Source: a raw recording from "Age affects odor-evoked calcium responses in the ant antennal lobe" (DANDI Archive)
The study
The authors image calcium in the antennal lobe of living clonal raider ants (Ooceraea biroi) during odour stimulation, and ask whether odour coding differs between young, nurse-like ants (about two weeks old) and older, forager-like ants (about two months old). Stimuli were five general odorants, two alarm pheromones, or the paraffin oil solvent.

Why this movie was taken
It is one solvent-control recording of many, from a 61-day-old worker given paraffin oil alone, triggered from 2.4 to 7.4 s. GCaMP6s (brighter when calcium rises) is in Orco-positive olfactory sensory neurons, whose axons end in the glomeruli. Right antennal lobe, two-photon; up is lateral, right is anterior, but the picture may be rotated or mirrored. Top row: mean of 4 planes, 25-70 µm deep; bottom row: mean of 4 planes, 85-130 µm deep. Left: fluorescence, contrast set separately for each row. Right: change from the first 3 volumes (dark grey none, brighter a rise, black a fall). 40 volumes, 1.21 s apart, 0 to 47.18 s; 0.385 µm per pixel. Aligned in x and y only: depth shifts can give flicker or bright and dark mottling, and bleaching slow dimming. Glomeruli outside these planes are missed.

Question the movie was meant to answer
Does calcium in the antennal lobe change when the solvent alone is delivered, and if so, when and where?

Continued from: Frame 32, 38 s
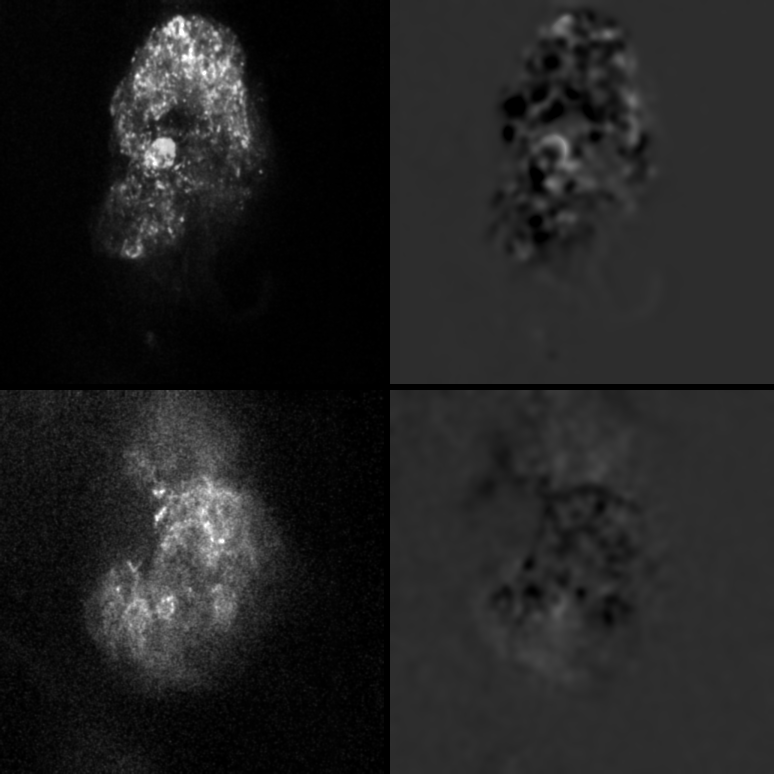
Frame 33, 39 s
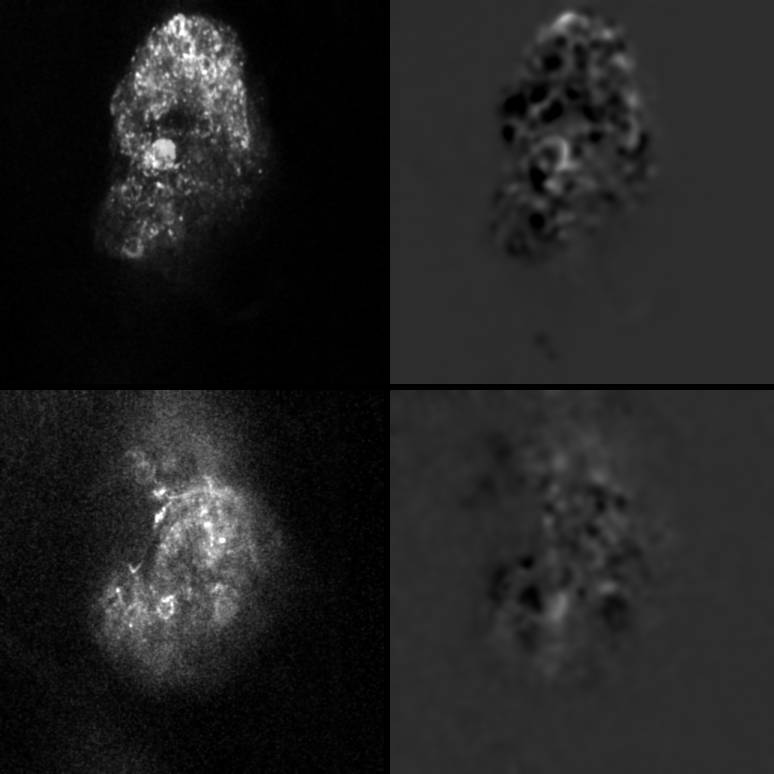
The sensory axons still show no recognisable solvent response about 32 s after the pulse ended, and the deep lobe has slid back toward its earlier depth within one volume. The axons along the deep margin sharpen into a continuous curved bundle, so the dark arc largely vanishes and the diffuse rise in the lower neuropil shrinks. A calcium surge could brighten axons, but here they mostly return to near their starting brightness rather than far above it.

The small deep glomerulus that had dimmed at 38 s brightens again to about 20% above its start, more strongly on two sides but in its centre too, as the loss beside it merges into a larger patch. A local calcium rise therefore remains possible. Its return together with the margin axons suggests that the dip was displacement, which leaves open why the glomerulus is brighter than at the start.

The shallow lobe shifts too: terminals at one tip form a brighter rim, the ring-like glomerulus at the far end dims, and the specks outside the lobe disappear. The compact glomerulus keeps only a partial rim.

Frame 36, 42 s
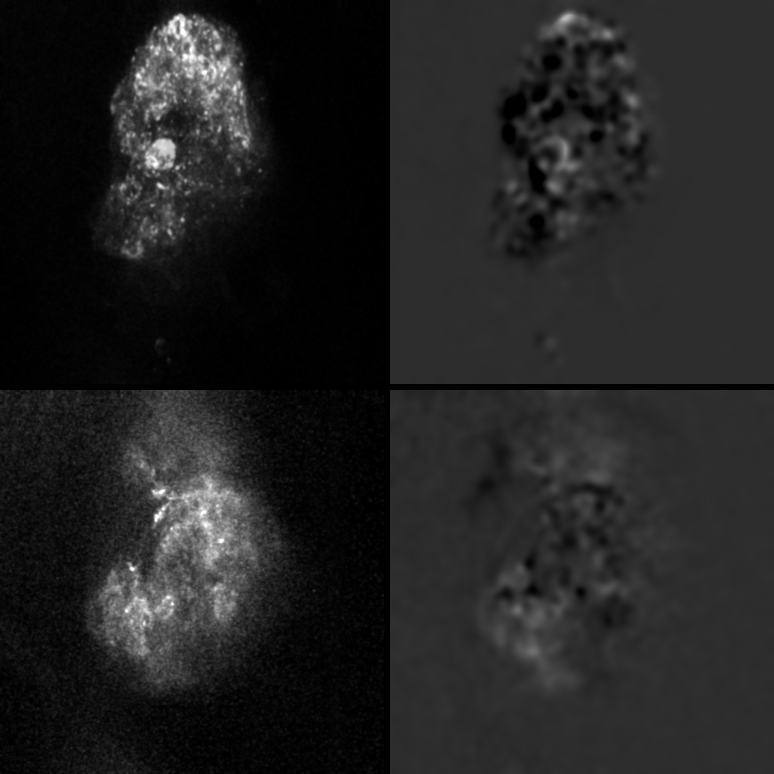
The sensory axons still show no recognisable solvent response about 35 s after the pulse ended, and the deep lobe is probably returning toward the displaced position it held at 38 s. The curved axon bundle along the margin loses definition and leaves a dark arc from 41 s. One volume later, patchy brightness spreads through the lower neuropil, up by about a quarter in places, as a different set of glomerular outlines appears. A calcium rise across several glomeruli could brighten that region, but the new outlines point to different tissue in the planes.

The small deep glomerulus is raised all the way round at 40 s, by about 25%, then falls to about 10% by 42 s as the dark arc returns. It has now dimmed twice with this shift without reaching its starting level. Those dips probably come from displacement, but they neither support nor exclude a slower calcium rise underneath.

In the shallow planes, the specks outside the lobe return by 42 s, while the compact glomerulus keeps its partial rim. Dark spots along one flank persist, so bleaching or lowered calcium may add to displacement there.

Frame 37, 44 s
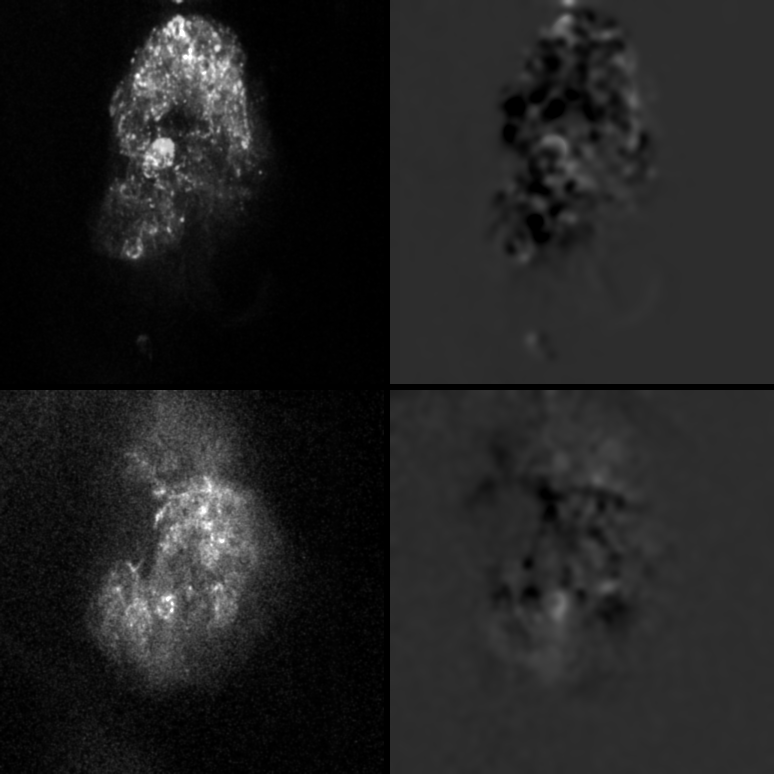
The sensory axons still show no recognisable solvent response about 36 s after the pulse ended, and the lobe is probably deforming again rather than repeating one simple shift. In the deep planes, the same two stretches of the axon bundle that brightened after the pulse now fall about 15% below their starting level, forming a branched loss that joins the dark arc along the margin, while the patchy rise across the lower neuropil subsides. Falling axonal calcium could dim the bundle, but the simultaneous changes elsewhere favour displacement.

The small deep glomerulus brightens again to about 20% above its start, stronger on one side, although the margin stays dark. Its brightness is therefore not strictly tied to the margin's position. A local, spontaneous calcium rise remains possible; uneven tissue movement is likelier.

In the shallow planes, the far-end glomerulus regains its ring as terminals around it darken. The specks outside the lobe shift sideways and a bright structure appears beyond the opposite tip, directly supporting movement.

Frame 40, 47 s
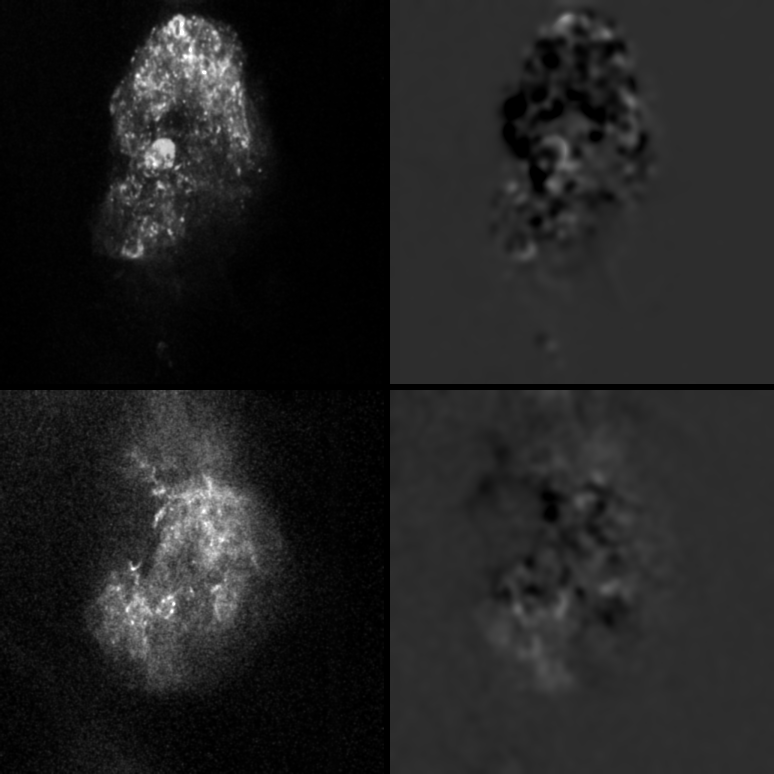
The sensory axons end the recording, about 40 s after the pulse, with no recognisable solvent response, and the lobe is still shifting. In the shallow planes, the far-end glomerulus alternates between a brighter crescent at 45 and 47 s and a weaker one at 46 s, while the loss beside it shrinks, returns and shrinks again. The specks outside the lobe change position too, so displacement fits better than repeated firing. The compact glomerulus keeps its one-sided crescent; dark patches along the lobe's flank merge, where bleaching or lowered calcium may contribute.

In the deep planes, the two bundle stretches that had brightened after the pulse stay about 15 to 25% below their starting level through 47 s. Axons merely returning to rest should not undershoot like this, so different tissue probably now lies in the planes. The margin's dark arc breaks up by 45 s, and the lower neuropil brightens patchily again at 47 s without it; weak local calcium remains possible, but uneven deformation is likelier. The small deep glomerulus is still slightly raised at the end.

A strong, pulse-locked response is absent from the sampled glomeruli; small or unsampled ones cannot be excluded.

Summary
Olfactory sensory neurons carry odour signals from the ant's antenna to the antennal lobe, where, from other work, axons sharing a receptor converge on one glomerulus. Calcium entering their terminals drives transmitter release and brightens GCaMP6s. An odour should therefore brighten the terminals of particular glomeruli together. They may form only a rim, since in honeybees sensory axons end mainly in the outer part of each glomerulus (PMC4148592).

With paraffin oil alone (2.4 to 7.4 s), no such pattern followed the pulse. Mottling was already present before the trigger and strengthened afterwards. Two stretches of the deep axon bundle brightened: the upper by about 25% as the trigger began, the lower abruptly at 10 s, peaking near 75% at 11 s. Both stayed raised, with dips, to 21 s, had nearly gone by 24 s, and by 44 to 47 s were 15 to 25% below their start. A deep loss near the bundle's lower end was strongest from 25 to 34 s. Beside it, one small glomerulus brightened from 30 s and stayed 10 to 25% up. At 38, 42 and 47 s the lower deep neuropil brightened diffusely. In the shallow planes, the compact glomerulus had already become a smoother cap by 2 s, too early for a solvent response, while dark patches spread on the flank through 47 s. Paired rises and losses, and axons appearing and vanishing, suggest that the living tissue moved repeatedly through the planes.

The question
The movie answers partly. Fluorescence changes throughout, but I see no convincing calcium response to the solvent. During and just after the pulse no whole glomerulus brightens at onset or offset, and no glomerulus-sized patch of the shallow lobe rises by more than about 18%. In two ethanol recordings labelled as the same ant, such patches rose by about 30% in the shallow planes and 50% in the deep planes within 7 to 8 s, although movement is strong there too. This ant could therefore probably respond. The axon-bundle rise is the main ambiguity. It is the largest change soon after the pulse and overlaps the time when an odour response would be strong. But its upper part began with the trigger, no glomerulus visibly followed, and a fine branch beyond the lobe appeared in much the same volumes (10 to 18 s), as expected if a new layer of axons entered the planes. The later changes (17 to 47 s) are mostly crescents, rims or paired rises and losses, which fit displacement better. A strong pulse-locked response in these planes is unlikely. Weak responses, suppression, or responses in unsampled glomeruli remain possible.

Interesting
1. Two neighbouring stretches of the deep axon bundle brighten together (10 to 18 s), later fade and finally fall below their start (44 to 47 s). Calcium in a few axons is possible, but bright axons entering and leaving the planes is likelier. Confidence in activity is low. Faster, finely spaced volumes with a calcium-independent fluorophore in the same axons would separate the two.

2. One small deep glomerulus stays raised from about 30 s, in its centre as well as its rim, dipping when the lobe shifts (38 and 42 s). Spontaneous activity in one receptor class is possible, but a lasting shift of the lobe is likelier, because the shallow margin brightens from 31 s too. It starts more than 20 s after the pulse, so it is unlikely to be a solvent response. The same two-fluorophore test would decide.

3. Discrete, roughly glomerulus-sized dark patches appear on the shallow flank from 4 s, then persist and spread (25, 38 and 47 s). Certain terminals may lose resting calcium, perhaps through presynaptic inhibition, as described in flies (PMC4994068). Bleaching and slow drift are at least as likely, so confidence is low. Recordings without a pulse, at matched laser power, and blocking GABA receptors would test this.

4. The lobe appears to deform unevenly, as shallow and deep structures change differently between volumes. I am fairly confident of movement, but its source is a guess: muscle or haemolymph pumping. Filming the antennae, mouthparts and heartbeat during imaging could show which movements match it, and whether the pulse triggers any.

